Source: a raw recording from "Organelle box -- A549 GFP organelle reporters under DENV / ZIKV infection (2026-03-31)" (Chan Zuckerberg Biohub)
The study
Live human A549 lung adenocarcinoma cells, each well carrying one GFP-tagged organelle marker (SEC61B, TOMM20, EEA1, PEX3, CLTA or RAB11A), were imaged in 3D every 6 h on a spinning-disk confocal. The collection compares two uninfected wells with dengue- and Zika-infected wells; the movies listed for this marker are uninfected (A4, B4) and dengue (C4).

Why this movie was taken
It is one uninfected control field, from well B4; no virus was added. Left: GFP-tagged PEX3, a peroxisome marker, as a maximum projection that may not span the whole cell depth. Right: label-free phase of the same field, one plane, reconstructed from brightfield. Scale 0.352 µm per pixel. There are only 4 frames, at 0, 6, 12 and 18 h after the first; filming began a few hours after virus was added to the infected wells. Contrast is fixed, GFP is shown with gamma 0.7 and reduced in size, and the brightest parts can saturate. Bleaching, drift and focus are uncorrected. Cells can move, divide or detach unseen between frames. Fields of one well may overlap and are not independent replicates. The field was not chosen for what it shows and may be uneventful.

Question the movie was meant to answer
Without virus, how do the distribution and brightness of the PEX3 signal, and the number and shape of the cells, compare across the four time points, if they differ at all?

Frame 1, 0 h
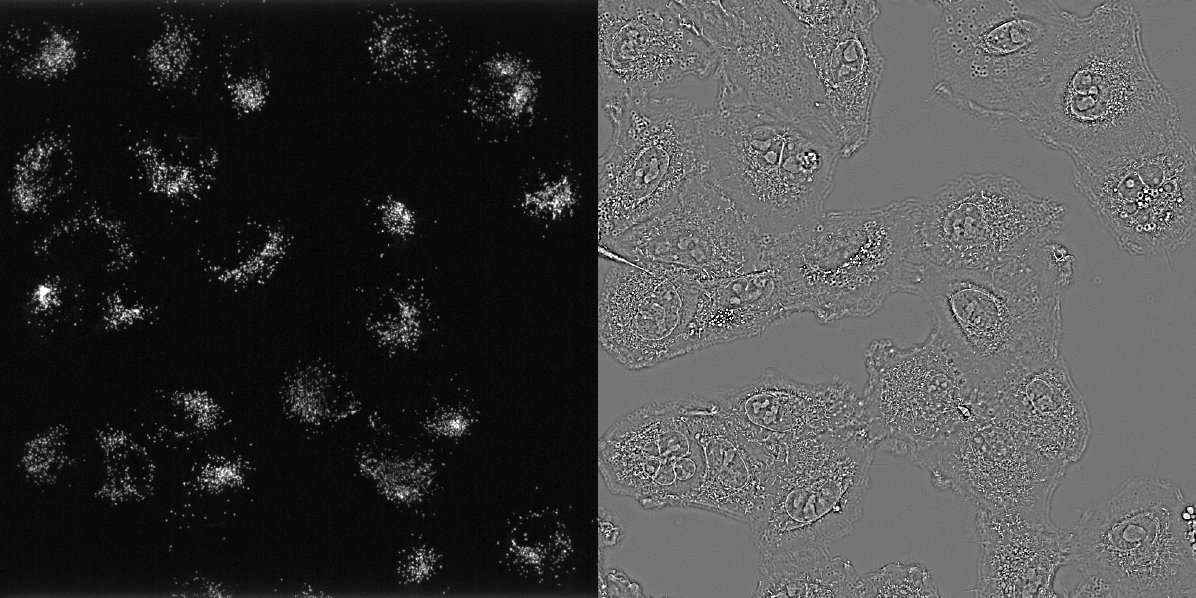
These uninfected A549 cells keep their peroxisomes as many separate small organelles, gathered mostly around the nucleus. PEX3 sits in the peroxisomal membrane, where it docks PEX19 carrying newly made membrane proteins, so the GFP puncta report where peroxisomes lie. Peroxisomes oxidise very-long-chain fatty acids, break down hydrogen peroxide and help make ether lipids. In mammalian cells they move along microtubules, multiply by growth and division, and are removed by pexophagy. They also host MAVS antiviral signalling, and other work found that dengue and West Nile capsid proteins bind PEX19 and reduce peroxisome numbers. This control asks how much peroxisomes and cells change over 18 h without virus.

At the start, the cells are flat and well spread, joined in islands with open substrate between them. Most show intact nuclei with nucleoli, and I see no clearly rounded mitotic cell; a few carry large vacuoles or droplets. About two dozen puncta groups are visible, and their arrangement differs between cells: some peroxisomes ring a dark nuclear area, others form a crescent along one side, and some crowd into a tight patch, probably near the microtubule-organising centre. The thin margins hold few. In the tightest patches, projection and saturation could make neighbouring peroxisomes look merged.

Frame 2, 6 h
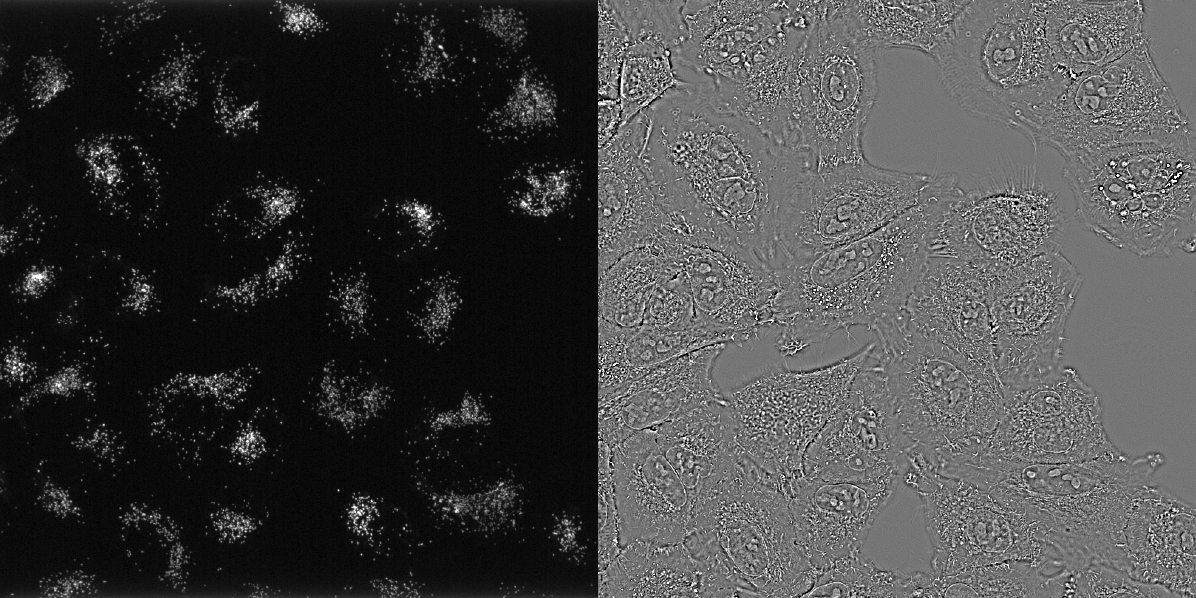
Without virus, the A549 population is filling open substrate while its peroxisomes stay numerous and separate. The cells now pack more closely: open substrate falls from about 23% to 11% of the field, and the channel between the upper and lower islands has shrunk to small pockets. Spreading and migration probably closed it, along with division: where one central cell stood, two neighbours now each have a nucleus and their own similar peroxisome cluster. That fits daughters sharing the mother's organelles, but the 6 h gap hides any mitosis, and a cell moving in could look the same. A second possible pair, at the left edge, looks unequal. Where one large-nucleated cell held a tight patch, two abutting cells now have smaller nuclei; one holds the tight patch and the other only about ten dim puncta. In cultured mouse mammary cells, some divisions do split peroxisomes unequally (PMC12033372).

PEX3 groups rise from about 25 to the mid-thirties, without an obvious field-wide change in puncta brightness. Peroxisomes still form crescents, partial rings and tight patches beside nuclei, so this variety is normal here. One cell at the free edge now covers less area and trails fine retraction fibres, yet keeps its compact patch. The vacuolated cell at the right persists, so vacuoles alone do not signal infection or imminent death.

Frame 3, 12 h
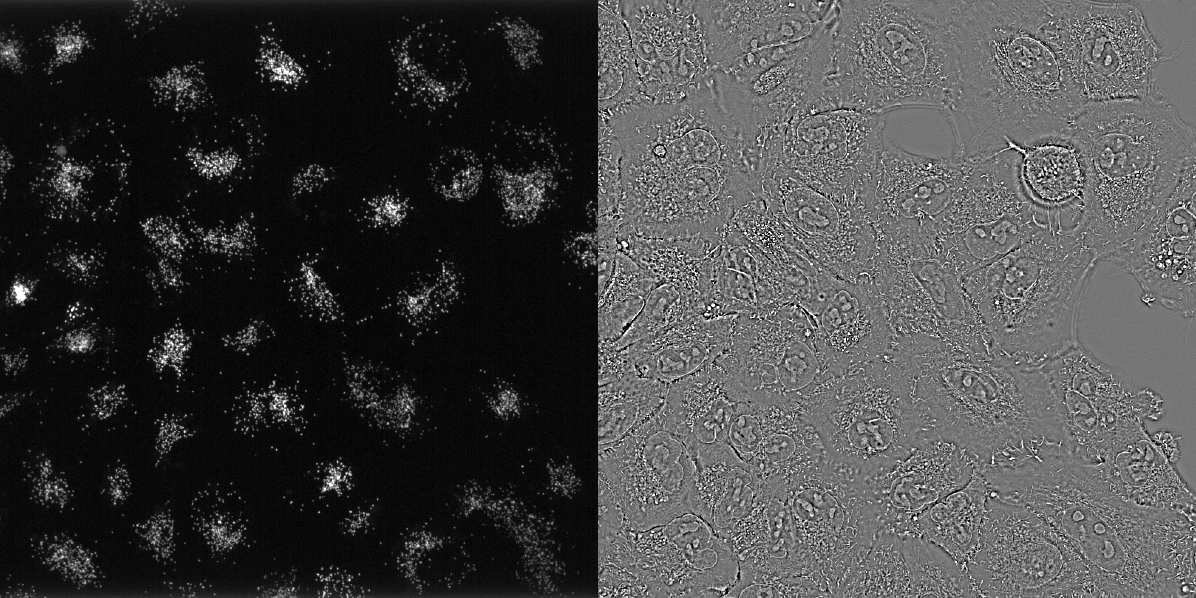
The uninfected cells keep crowding into a nearly continuous sheet, and one of them may be dividing. The lower pockets have closed, the upper bay has shrunk to a small hole, only about 4% of the field is still open, and PEX3 groups rise from the mid-thirties to the mid-forties. Division and inward movement could both contribute, while smaller spread areas show the cells sharing substrate.

Near the open edge, one cell has rounded up to about 20 µm but stays tethered by thin fibres, as mitotic cells do, and no nuclear outline shows; a detaching, dying cell remains possible. Its peroxisomes avoid a coarse central area, probably the chromosomes, and are lopsided: a crowd on one side and a sparse shell elsewhere. In HEK293 and HeLa cells, peroxisomes gather at both spindle poles, which helps daughters inherit equal numbers (PMC2633614). Two such clusters are not evident here, so the mitotic stage is uncertain.

Elsewhere puncta stay separate, without an obvious field-wide brightness change. One cell at the left has a denser, saturated patch, so tight clustering also occurs without virus, and a cell beside it holds only about a dozen unusually bright puncta. The large, apparently binucleate cell keeps its arc of peroxisomes; a diffuse round signal beside it matches a vesicle in phase, perhaps an autofluorescent or lysosomal body.

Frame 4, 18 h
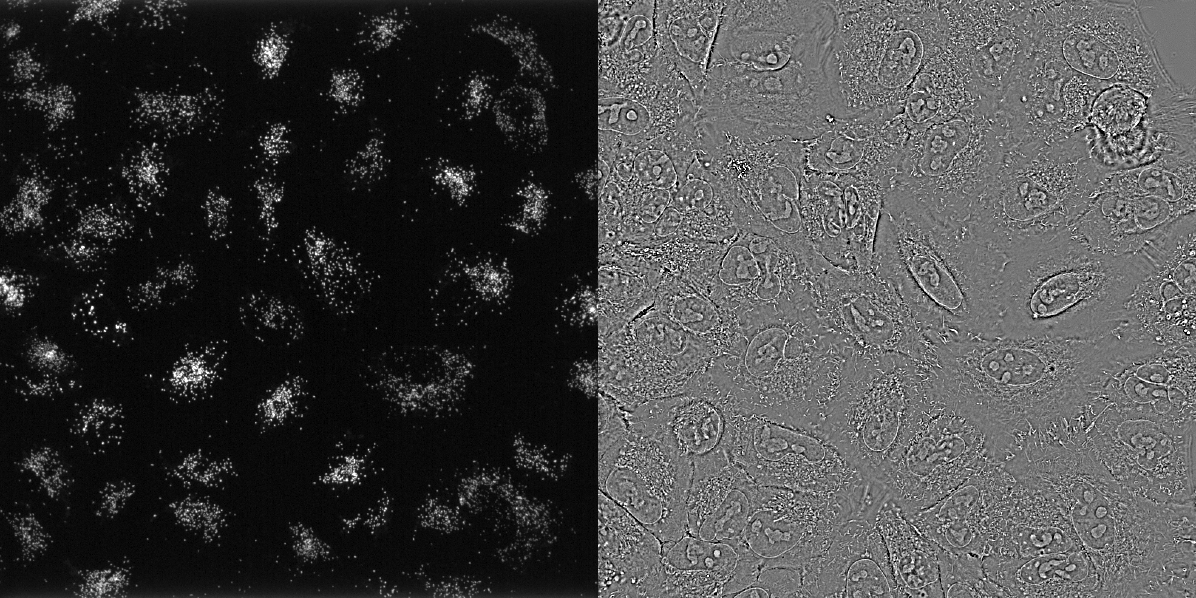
Without virus, the cells have nearly completed a continuous sheet, and peroxisome distribution still varies mainly from cell to cell. The upper hole and right-hand bay have closed, leaving open substrate, under 1% of the field, only at the upper right corner. PEX3 groups rise from the mid-forties to about fifty, consistent with division plus inward movement.

The rounded cell's fate is unresolved: flat cells occupy its former place, so it may have divided and respread, or moved. About 30 µm away, a blebbed, rounded mass has a dim shell of PEX3 puncta around a cleared centre; it could be that same cell, another dividing cell or a dying one. Toward the lower left, another cell is rounded, to about 18 µm, but nucleolus-like bodies remain and most of its peroxisomes lie to one side, so it could be early in mitosis or simply poorly spread.

The saturated left-hand patch now resolves partly into puncta, favouring crowding over true fusion. Near it, one cell has only about 30 puncta around its nucleus, nearly twice as bright as typical ones, and is probably the same cell that showed a few at 12 h; larger peroxisomes, clumping or higher PEX3-GFP could explain them. Neither widespread PEX3 loss nor clumping appears, so isolated odd cells alone would not indicate infection.

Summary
PEX3 sits in the peroxisomal membrane and recruits PEX19 with newly made membrane proteins, so its GFP puncta report where peroxisomes lie. In mammalian cells, microtubules position these organelles, growth and division multiply them, and pexophagy removes them.

At 0 h, the uninfected A549 cells formed spread islands, with peroxisomes gathered beside nuclei in rings, crescents or tight patches. By 6 h, the cells had closed much of the channel between islands. By 12 h, they formed an almost continuous sheet, and by 18 h, open substrate remained only at one corner. PEX3 groups roughly doubled, from about 25 to about fifty, probably through division plus inward movement.

One cell rounded up at 12 h with a lopsided peroxisome crowd and a sparse shell. At 18 h, a blebbed mass had a dim peroxisome shell and another rounded cell kept its peroxisomes mostly to one side. Any of these could be mitotic, but no division was seen and the blebbed mass could be dying. Through this crowding, most cells kept many separate perinuclear peroxisomes.

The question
The movie answers partly. Cell number clearly rises: PEX3 groups go from about 25 (0 h) to the mid-thirties (6 h), mid-forties (12 h) and about fifty (18 h), a rough count. Open substrate falls from 23% to 11%, 4% and under 1%. The cells change from spread, open-edged islands to a crowded sheet, and occupied area per PEX3 group falls by about a third; some large, flat cells remain.

PEX3 stays punctate and mostly perinuclear, varying more between cells than between times. Median punctum brightness is steady, while detected puncta rise about 55%, less than the groups do, so each group may hold somewhat fewer; crowding, projection and focus could also hide puncta. Two other uninfected fields, one from each control well, also lost open substrate and gained puncta at steady median brightness. This is still too few fields to represent all uninfected cells, and no infection effect was tested.

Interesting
1. A very tight, bright peroxisome patch recurs near the left edge in all four frames. Between 0 and 6 h its cell may have divided unequally, leaving the patch in one cell and about ten dim puncta in its neighbour. Identity is moderately likely, mechanism speculative. Track every 10 min with centrosome, tubulin and DNA markers, and count peroxisomes in both daughters.

2. One left-hand cell has about 30 bright, apparently enlarged puncta at 18 h, and probably about a dozen at 12 h; it may be that peroxisome-poor neighbour. Fewer inherited organelles, reduced peroxisome division, clumping or high PEX3-GFP could explain it; I am confident of the appearance, not the cause. Stain PMP70 and catalase at super-resolution, measure GFP, and test DRP1 or PEX11β rescue.

3. A large, spread cell at the lower right holds dim, widely dispersed peroxisomes at 6, 12 and 18 h, around one very large nucleus (about 27–35 µm long) with several prominent nucleoli. Peroxisome spread may scale with cell size or ploidy; that it is one cell is fairly likely, the scaling a guess. Segment cells with membrane and DNA dyes, and count peroxisomes per volume in full 3D stacks.

